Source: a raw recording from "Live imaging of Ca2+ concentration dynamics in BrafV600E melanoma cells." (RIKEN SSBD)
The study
The authors ask what triggers calcium changes in mouse tumour cells, which they use as a proxy for prostaglandin E2 secretion. The collection includes intravital movies of tumours of different ages and host treatments, recordings of cultured parental and Tbxa2r-knockout cells, and whole-mouse bioluminescence.

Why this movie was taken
It is one of the intravital recordings of parental tumours, here 10 days after implantation. BrafV600E mouse melanoma cells expressing GCaMP6s form a subcutaneous tumour, imaged by two-photon microscopy (930 nm) in a skin flap of an anaesthetised mouse. No stimulus or drug is recorded. Green is GCaMP6s, brighter when cytosolic calcium rises; steady brightness may also reflect expression level or autofluorescence. Blue is second-harmonic signal, mainly collagen. Channel identities are inferred. Single panel and single optical plane; 101 frames, one every 6 s, over about 10 min; 0.552 µm per pixel, field about 283 µm wide. Lightly smoothed, with fixed contrast. Motion and focus drift are not corrected, so shifts, streaks or brightness changes can come from tissue movement.

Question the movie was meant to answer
Does calcium in the tumour cells change during unstimulated imaging at this tumour age, and if so, in which cells, how often and for how long?

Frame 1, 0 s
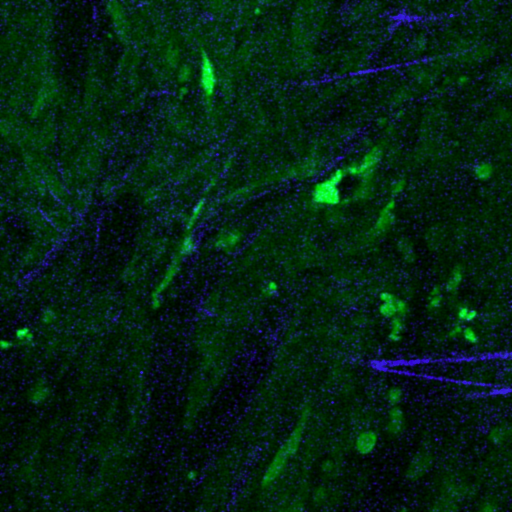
This is a living subcutaneous melanoma, in which BrafV600E tumour cells sit among collagen, vessels and host cells. A resting tumour cell pumps calcium out of its cytosol, so GCaMP6s stays dim. Signals acting through Gq-coupled receptors can release calcium from the endoplasmic reticulum and open entry channels. The thromboxane receptor encoded by Tbxa2r, knocked out elsewhere in this collection, is one such receptor. Elsewhere, raised calcium is known to activate cytosolic phospholipase A2, which frees arachidonic acid for prostaglandin E2 synthesis, hence its use as a proxy. With no stimulus recorded, the movie asks whether cells fire on their own.

At the start most of the tissue appears quiet: broad, elongated cells, probably melanoma cells, are barely above background and lie in loose, aligned streams, with sparse collagen fibres between them. A few cells stand out, including a compact spindle cell, a long thin cell stretched beside collagen, and a very bright angular cell bordering a dark round space, perhaps a vacuole or a small vessel. Their brightness could mean high calcium or simply strong expression. The small, granular clusters near the forked collagen fibre may be autofluorescent phagocytes or dying-cell fragments. Only change over time will separate these possibilities.

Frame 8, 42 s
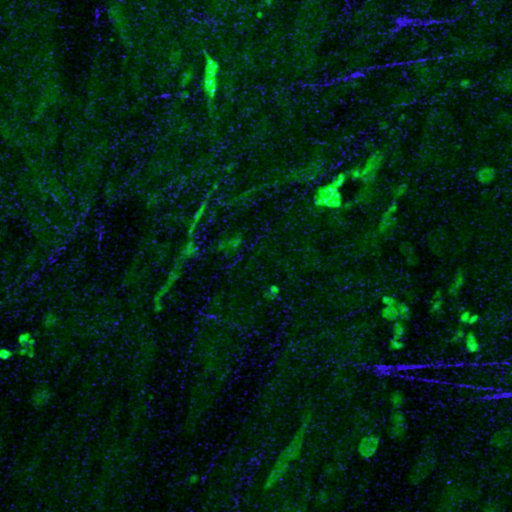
The tumour cells show no calcium spike in these first 42 s: the dim, streaming cells remain near background, and no cell flashes clear of frame-to-frame flicker. Their pumps are probably matching the small calcium leak into the cytosol, with no receptor signal strong enough to empty the stores. A large tapered cell beside the oval cell brightens gradually by about a fifth. The oval cell and the main granular cluster also gain signal, so a shift in depth could explain this as well as slow calcium accumulation.

The angular cell beside the dark space and the spindle cell keep roughly their starting brightness. In other non-excitable cells, store-release spikes often fade within tens of seconds, so this steadiness weakens the idea that we caught these cells at the peak of a brief spike. Strong GCaMP6s expression or sustained high calcium remain possible. The spindle cell looks broader at its upper end, but the collagen fibres also shift and change outline, so the tissue has probably moved slightly through the focal plane. The granular clusters keep their arrangement, compatible with autofluorescent phagocytes or debris.

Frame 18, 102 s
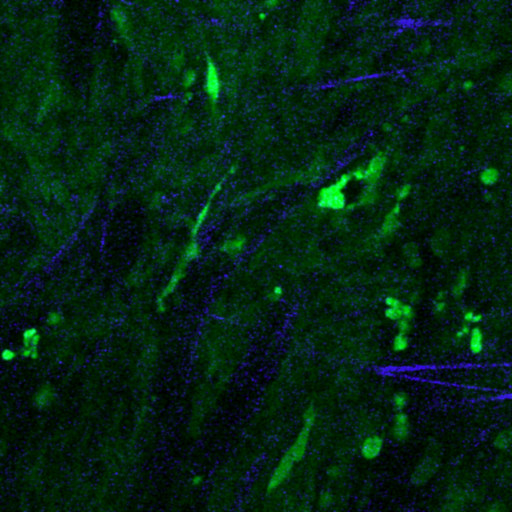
The tumour cells produce no calcium spike past 100 s: no dim, streaming cell flashes, and no rise spreads from one cell to its neighbours. Rapid spontaneous firing is therefore rare here or slower than this window, and a spike lasting less than one 6-s frame could be missed.

Slower brightening is present. The rounded cell toward the tumour's right side gains about half its signal between 42 and 102 s, and the large tapered cell beside the oval cell stands about one and a half times above its starting level. The oval cell and the main granular cluster also gain signal, while the angular and spindle cells hold nearly steady. Several unrelated bodies rising together while the tissue slides fit a drift in depth better than separate calcium rises, although the tapered cell keeps the same outline.

The angular cell's steady brightness makes a single short store-release spike still less likely but cannot separate strong GCaMP6s expression from sustained high calcium. More of the thin rim around its dark space comes into view, so the labelled material probably wraps that space. The spindle cell tapers smoothly again while staying bright, supporting the earlier reading that its broad end came from tissue movement.

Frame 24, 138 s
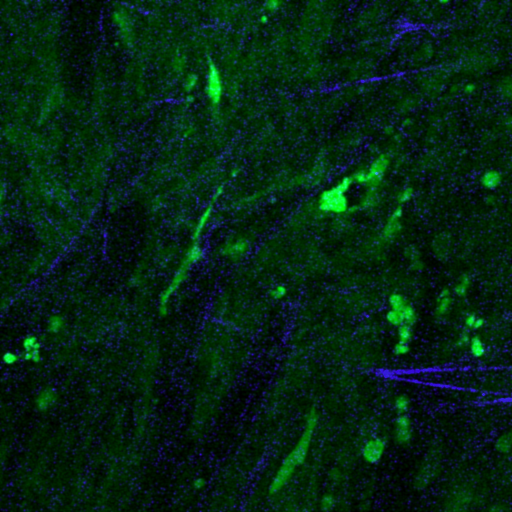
The tumour cells stay free of calcium spikes through 138 s. The streaming cells do not flash, the angular, spindle and long thin cells hold their signal, and the large tapered cell keeps its earlier gain with little further rise. By the study's proxy, nothing here suggests a burst of calcium-driven prostaglandin E2 output, although release at resting calcium would go unseen.

The granular clusters above the forked collagen change most: their lobes look plumper and more rounded, and a faint neighbouring cluster fills in. The main cluster's lobes merge, separate and fill out again within a few frames, while the spindle cell briefly broadens and then tapers again. Such reversals fit tissue moving in and out of the optical plane, probably with breathing, better than phagocyte crawling or calcium entry. The lobes are about 5–8 µm across, so they could be apoptotic bodies or engulfed material. GCaMP6s from dying tumour cells could then contribute to their steady glow alongside autofluorescence.

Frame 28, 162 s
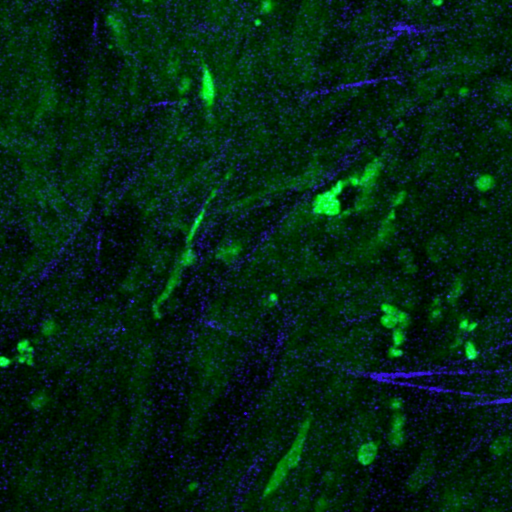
The tumour cells remain free of spikes through 162 s, so calcium pumping probably still balances leak in most of this plane. The streaming cells do not flash, and the angular, long thin and spindle cells hold their signal. The large tapered cell beside the oval cell is the exception: it gains roughly another tenth while the oval cell stays level, so a change in that cell alone becomes more plausible. With nearly three minutes covered, frequent large spikes lasting more than a few frames look unlikely, although rarer ones could still come.

The faint granular clusters that had filled in by 138 s fade again by 144 s and stay weaker, while the main cluster's upper lobe flattens. The spindle cell also broadens once more at 150 s and tapers by 156 s. Cells and collagen shift together, so changing optical slices explain this better than calcium transients or crawling.

One lobe of the main cluster now shows a dimmer centre inside a brighter rim. It could be a small cell whose nucleus excludes GCaMP6s, or a vacuolated or engulfed body, so the cluster need not be only debris.

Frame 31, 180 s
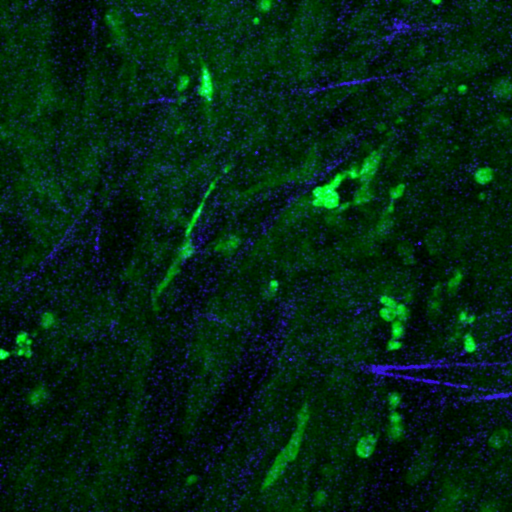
The tumour cells show no calcium spike through three minutes. The streaming cells do not flash, and the long thin and spindle cells hold their signal while the cells and collagen slide together by about 4 µm. This abrupt slide reverses part of a slow, roughly 6 µm drift since the start, as if the skin flap relaxes gradually and then springs back. Such movement need not alter calcium handling. The large tapered cell keeps its gain through the slide, which argues against lateral position as its cause.

The very bright cell beside the dark space now resolves into several rounded lobes, with an arm and thin rim still around the space, so "angular cell" was too simple a description. It could be a blebbing tumour cell, a perivascular phagocyte packed with fluorescent material, or several bodies pressed together. The lobes sharpen as the tissue shifts, so a new optical slice explains them better than blebbing over 18 s.

The main granular cluster keeps its ring-like lobe in every frame, so the dimmer centre is probably real structure. Nearby, one small pair fades while a slender body brightens slightly; these opposite changes fit focal drift better than coordinated calcium signalling.

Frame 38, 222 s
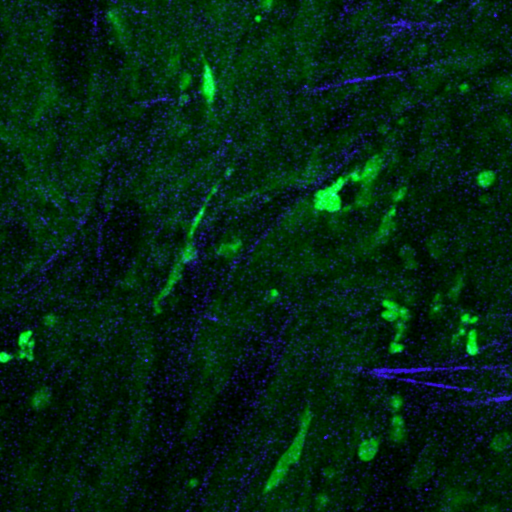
One tumour cell is slowly accumulating GCaMP6s signal while most others stay calcium-quiet through 222 s. The large tapered cell beside the oval cell gains more than a tenth in these 42 s and is now about twice its starting level, with the same outline and equally sharp edges. The oval cell stays level, and the compact spindle cell shows no sustained gain. A gradual calcium rise, from slow entry or weakened pumping, is therefore a reasonable candidate, although a slow change in depth is not excluded. No streaming cell flashes. The steady brightness of the spindle and many-lobed cells makes strong expression or autofluorescence likelier for them than sustained high calcium, since living cells usually pump a large cytosolic load back down.

The many-lobed cell keeps its arm and position, but its lobes blend into a more continuous mass. Active blebbing would probably have extended or withdrawn individual lobes, so this better fits a slightly different slice through a stable structure.

The ring-like lobe in the main granular cluster persists through 216 s, then flattens at 222 s as the cluster thins and a body in the neighbouring cluster lengthens. These abrupt changes at several sites again point to focal drift. The slender body that had brightened by 180 s also fades, so it gives no evidence of a calcium rise.

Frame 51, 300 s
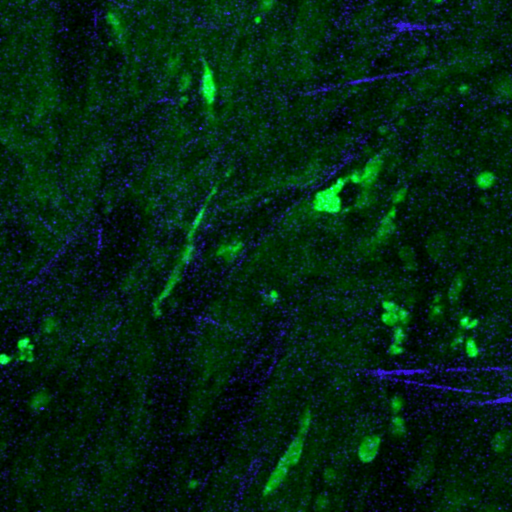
The tumour cells produce no calcium spike to five minutes, half of the recording. No streaming cell flashes, and the spindle, long thin and many-lobed cells keep their signal. The large tapered cell holds its roughly twofold gain and rises only slightly further, so its change is a slow climb rather than a discharge that pumps clear within a minute. If each of the dozen or so distinct cells fired a long spike every few minutes, several should have appeared by now, so such firing is probably rare here. Dim cells may carry too little GCaMP6s to report small rises, some bright bodies may be autofluorescent, and no stimulus shows which cells can respond.

The main granular cluster regains its plump, ring-like lobe by 234–246 s and keeps it to 300 s, while the neighbouring lengthened body shortens again. The flattening at 222 s was therefore a passing optical slice, not collapse or clearance of a dying cell. The cluster's bodies keep their arrangement, so nothing suggests phagocytic uptake or crawling on this timescale. The dark space stays open beside the many-lobed cell, fitting a stable vessel or cavity.

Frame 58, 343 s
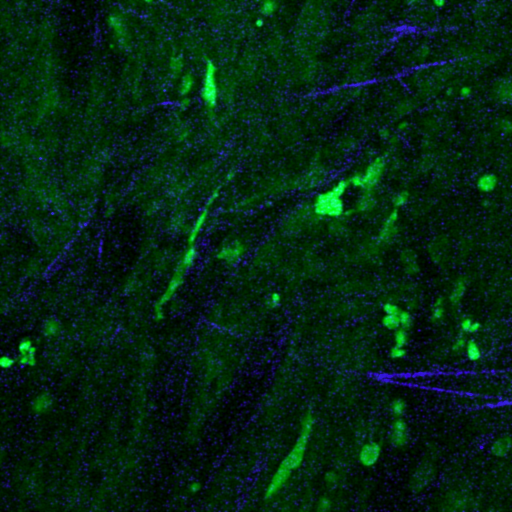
The tumour cells show no calcium spike through 343 s: no streaming cell flashes, no rise passes between neighbours, and the spindle, long thin and many-lobed cells hold their signal. Resting calcium handling probably continues in most of the plane. The large tapered cell stands slightly higher again, at a little over twice its starting signal.

The small changes elsewhere point to a slightly different slice. More of the long collagen fibre and a short side branch come into view, and the forked fibre shows its two arms more clearly. Collagen's second-harmonic signal does not depend on calcium, so it acts as an internal control for this movement. Over the same interval the slender body beside the dark space narrows and dims a little, and the oval cell below the forked fibre looks rounder. Neither needs a calcium change or active reshaping.

The main granular cluster keeps its lobes and their arrangement for the whole 43 s, so its bodies look stable here. That fits settled debris or a stationary phagocyte, and gives no sign of dying cells actively fragmenting.

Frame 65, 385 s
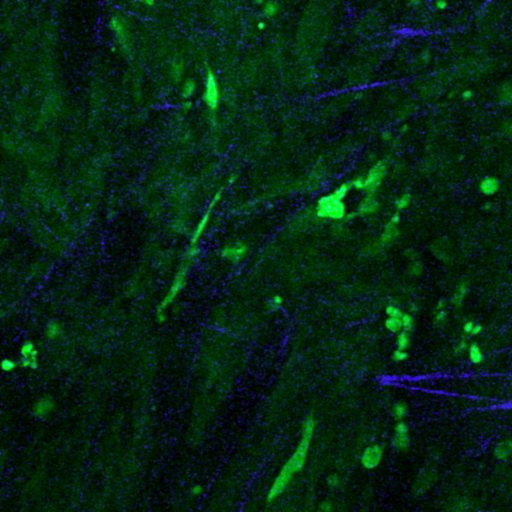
Two cells are gaining signal slowly while the rest of the tumour shows no calcium spike through 385 s. The large tapered cell climbs by about a tenth more, to roughly two and a half times its starting level. A faint, broad cell beside the upper part of the long thin cell begins to stand out from the tissue. Slow calcium entry could raise both, but the broad cell is blurred, so it may be coming into the plane. No streaming cell flashes, and the compact spindle and many-lobed cells stay bright.

The long thin cell narrows and then dims sharply along its middle in the last frame, at 385 s. Calcium pumps could lower GCaMP6s signal this quickly, but a fall in calcium alone would not thin the cell's outline. Over the same interval the long collagen fibre loses its side branch and part of its length, while a curved fibre appears near the small bright body. A new slice through a tilted, slender cell therefore explains the dimming best, though a small local calcium decline cannot be excluded.

The main granular cluster keeps its lobes in order, again fitting settled debris or a stationary phagocyte.

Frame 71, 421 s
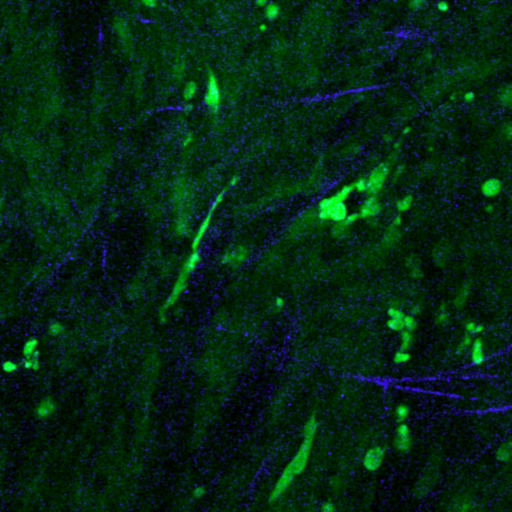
A broad, blurred cell beside the upper part of the long thin cell becomes distinct by 421 s, while no cell shows a calcium spike. Its signal starts to climb clearly from about 400 s. The far wall and lower arm around the dark space also brighten between 385 and 409 s, so a deeper or shallower slice accounts for part of the change. The broad cell keeps climbing rather than stepping up once, which leaves a slow calcium rise or a cell moving into the plane possible. The large tapered cell stops climbing and holds its gain.

The long thin cell regains its middle by 391 s, one frame after dimming, and then becomes brighter than before from about 403 s, while the small irregular cell beside it fades. The forked collagen now continues past its junction, so it is probably several fibres crossing or bundled rather than one that splits. The long cell's dimming therefore looks even more like a passing optical slice than a local calcium decline.

The many-lobed cell's rim closes more completely around the dark space, with beaded lobes joining along its lower side from about 409 s. The space is roughly 10 µm across, which suits a small vessel wrapped by a perivascular phagocyte or tumour cell, but without a vessel label or visible blood flow this remains a guess.

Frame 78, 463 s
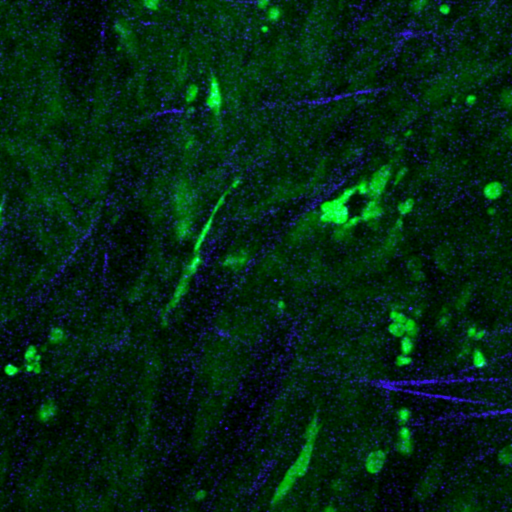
The broad cell beside the long thin cell keeps brightening to 463 s, gaining about another quarter over these 42 s, while no streaming cell flashes. The rim and far wall of the dark space rise far less steeply than in the previous interval, so the broad cell's climb does not simply copy the change of slice. It could be slow calcium accumulation, or a cell still approaching the plane. The large tapered cell, the compact spindle cell and the many-lobed cell hold their signal, so most cells here probably still match calcium removal to leak.

One bright sliver appears at the tumour's left margin by 451 s and is still there at 463 s. A calcium rise in a dim cell is possible, but the tissue has slid 1–2 µm in the direction that would carry an already bright cell into view, so entry into the field is likelier.

The many-lobed cell's rim stays closed around the dark space for the whole interval, which strengthens the idea of a stable cavity or small vessel wrapped by labelled material. The main granular cluster's lobes look rounder and more separate, some with dim centres, while their order is unchanged. They could be several small, packed cells or engulfed bodies, seen in a slightly different slice. The spindle cell's broadening at 427 s reverses by 433 s, as in earlier tissue movements.

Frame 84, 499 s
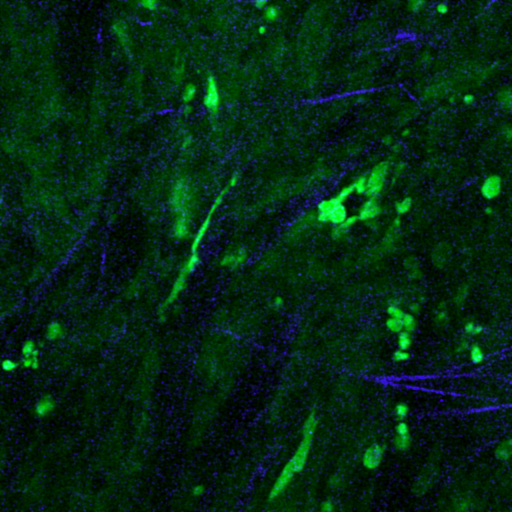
The broad cell beside the long thin cell reaches its brightest level near 499 s, about three times its level before 300 s, after climbing for well over a minute. A spike from store release would usually rise faster, so a slow calcium load, a leaking cell or a cell moving into the plane fits better. Several other cells are also brighter in this slice, so part of the gain is optical. No streaming cell flashes, and the large tapered, compact spindle, long thin and many-lobed cells keep their signal.

The sliver at the tumour's left margin is gone by 499 s, after the tissue slides about 1–2 µm back that way. This supports the earlier reading of an already bright cell crossing the field edge, rather than one that fired.

At 469 s a slender body near the main granular cluster and a small separate body both brighten, then fade by 475 s. A one-frame calcium spike is possible, but two distant bodies changing together while the main cluster's outline also shifts better fits a brief focal excursion. The long collagen fibre's side branch returns by 499 s, again fitting movement. The dark space stays open inside its labelled rim, so that structure remains stable.

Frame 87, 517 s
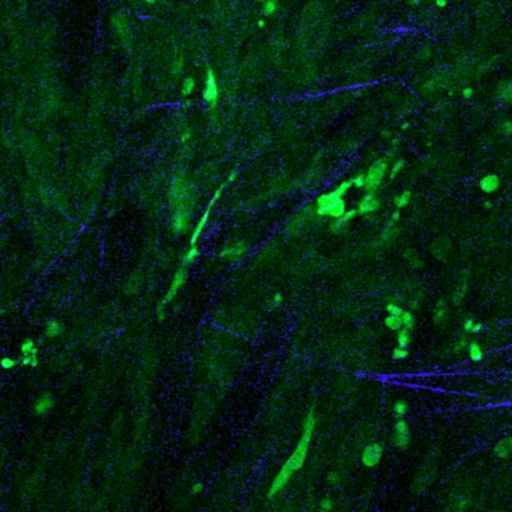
The broad cell beside the long thin cell stops climbing and stays near its peak to 517 s, while the large tapered cell rises slightly again. No streaming cell flashes, and the long thin, compact spindle and many-lobed cells remain bright, so pumping and leak probably remain balanced in most cells GCaMP6s can report on.

The tissue shifts unevenly. Cells in the upper part of the field move about 3–5 µm, while those near the lower margin move only 1–2 µm. Soft tumour tissue could be straining slightly as the animal breathes or the flap relaxes, although movement during a raster scan could look similar. Such a shift need not open calcium channels, and no new rise begins with it here.

The slender body beside the dark space becomes clearer by 505 s and stays so, while the collagen beside the compact spindle cell lengthens by 517 s. Both changes fit a new optical slice better than a calcium rise. The main granular cluster keeps its lobes in order, and the dark space stays open, so both structures remain stable.

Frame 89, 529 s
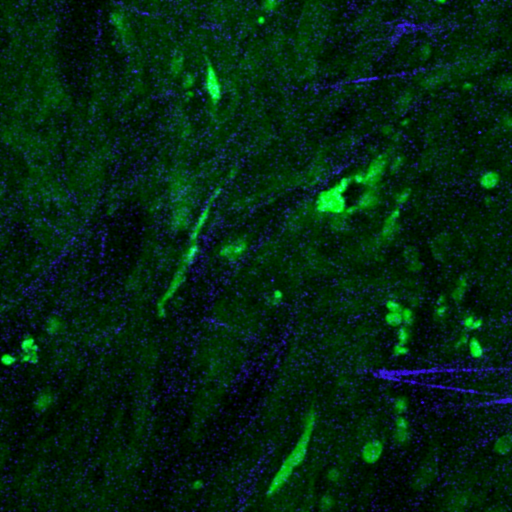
The tissue drops into a different optical slice by 523 s, and the broad cell beside the long thin cell loses about a quarter of its signal in one frame. Calcium removal could dim a cell this fast, but other structures change at the same moment. A slender cell just below the dark space fills in from a faint streak to a distinct wedge, the small irregular cell brightens, and the collagen beside the compact spindle cell shrinks away. Opposite changes in neighbouring cells, together with calcium-independent collagen, fit a tilted slice better than signalling.

The broad cell nevertheless remains about twice as bright as it was before 300 s, so the change of slice has not removed its whole gain. The large tapered cell holds its signal through the shift, which makes its slow climb hard to blame on the same movement. No streaming cell flashes, and the compact spindle and many-lobed cells stay bright.

The lobes on the far side of the dark space also dim, leaving that edge less distinct. How completely labelled material encloses the space therefore depends on depth, so the closed rim seen earlier may not extend along the whole structure.

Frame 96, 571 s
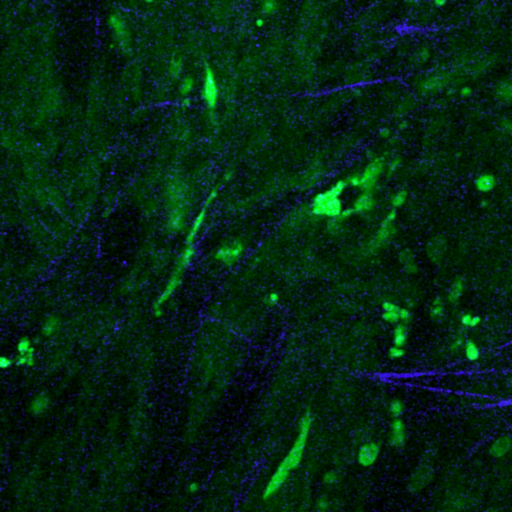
The large tapered cell brightens by another tenth and by 571 s carries about three times its starting GCaMP6s signal, with its outline unchanged. Slow calcium accumulation in that cell remains plausible. The broad cell beside the long thin cell holds a plateau at about twice its level before 300 s instead of returning to background. No streaming cell flashes, no rise passes between neighbours, and the compact spindle and many-lobed cells keep their signal, so most cells this plane can report on probably still match calcium removal to leak.

The main granular cluster keeps its plump, ring-like lobe through 565 s, then the lobe flattens by 571 s as the tissue slides about 2–3 µm. The same flattening at 222 s reversed, so a new optical slice is likelier than a body collapsing or being cleared. The collagen beside the compact spindle cell returns by 535 s, again fitting movement.

The oval cell below the forked fibre now shows dim patches inside a brighter rim. A nucleus or vacuoles excluding GCaMP6s could produce this, but one slice cannot tell which. The dark space stays open, and the lobes on its far side are distinct again, supporting the idea that its apparent enclosure varies with depth.

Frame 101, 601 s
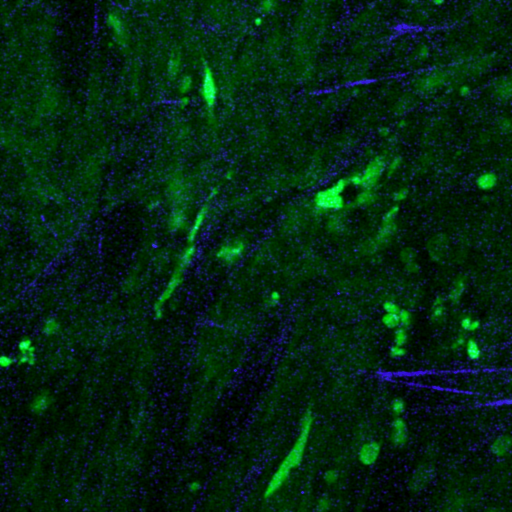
The tumour ends the recording without a calcium spike, but with slow gains retained in a few cells. The large tapered cell finishes about three times brighter than at the start, and the broad cell beside the long thin cell stays near twice its level before 300 s although most of the tissue has returned to the earlier slice. A faint elongated cell near the far end of the long collagen fibre also looks brighter. Slow calcium loading is one explanation; a cell moving in depth is another, especially for the two blurred cells.

The main granular cluster's flattened lobe is plump again by 577 s, confirming that it passed out of the optical slice rather than collapsing. The rounded cell near the tumour's right side changes from patchy to evenly filled with little change in outline, so a slice missing a nucleus or vacuole is likelier than calcium entry. The arm below the dark space fades and returns between frames, again fitting movement.

Over ten minutes no cell fires and recovers, so this plane gives no spike frequency or duration. By the study's proxy, there is no sign of prostaglandin E2 bursts driven by spikes. Missing receptor input, weak reporter expression, brief or small spikes, or active cells at other depths could explain this, and prostaglandin E2 itself was not measured.

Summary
BrafV600E melanoma cells normally hold cytosolic calcium low by pumping it out. Receptor-driven store release or calcium entry would brighten GCaMP6s. In other epithelia, calcium transients can trigger prostaglandin E2 release through cytosolic phospholipase A2, although only about one in ten does so [PMC10945702]. In this unstimulated day-10 tumour, no cell fired and recovered between 0 and 601 s. The compact spindle and many-lobed cells stayed bright, which fits strong GCaMP6s expression, autofluorescence or sustained calcium.

Slow changes did occur. A large tapered cell beside the oval cell brightened gradually to about three times its starting signal, with nearly the same outline. A broad, blurred cell beside the long thin cell became distinct by about 420 s, peaked near 499 s, and stayed at about twice its level before 300 s. Many other fluctuations were tissue movement: the tissue drifted slowly, sprang back around 160–180 and 500–530 s, and lay in a different optical slice from about 400 to 520 s, when many cells and collagen fibres changed together.

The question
The movie answers this partly. It shows no calcium spike, so no firing frequency or spike duration can be measured. In untreated tumours of this collection, whose age is not recorded, single cells flash several-fold for roughly a minute and then recover. Comparable flashes that tripled a cell's signal should mostly have been detected here; a mere doubling of a dim cell, or a spike within one 6-s frame, could be missed. Large spikes are therefore rare in this plane.

Two cells may have changed calcium slowly. The tapered cell climbed over ten minutes, largely independent of the slice changes. The broad cell began to rise between about 320 and 400 s. Its fall at 523 s coincided with a slice change, but it stayed elevated when most of the tissue returned to its 280–370 s slice. Some nearby structures did not return fully, so depth remains a possible cause. No calcium-insensitive reporter is present, and prostaglandin E2 was not measured.

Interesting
1. The slowly brightening tapered cell. Its width and edge sharpness barely changed while its signal tripled, and neither the oval cell after the first 100 s nor the compact spindle cell climbed with it. Slow calcium entry, failing pumps or membrane damage could do this; a slow depth change is not excluded. Confidence in the rise is high, in calcium as its cause moderate. Fast z-stacks with a calcium-insensitive reporter in the same cells would test it.

2. The late-appearing broad cell. It could be a slow calcium rise, a leaking or dying cell, or a host or tumour cell moving into the plane. Confidence in its appearance is high, in calcium as the cause low. The same z-stacks plus a viability dye would separate these.

3. The dark space inside labelled material. It persists for ten minutes, about 10 µm across, with enclosure that varies by slice, which suits a small vessel or cavity wrapped by tumour cells or phagocytes. Confidence is moderate that it is a stable structure, low that it is a vessel. Injected fluorescent dextran plus endothelial and macrophage labels would test this.

4. Stable clusters of rounded bodies. Several lobes have dim centres and keep their order for ten minutes. They could be apoptotic bodies, engulfed material or small packed cells. Confidence in their stability is high, in their identity low. Annexin V, nuclear and macrophage labels, with spectral separation of autofluorescence, would help.

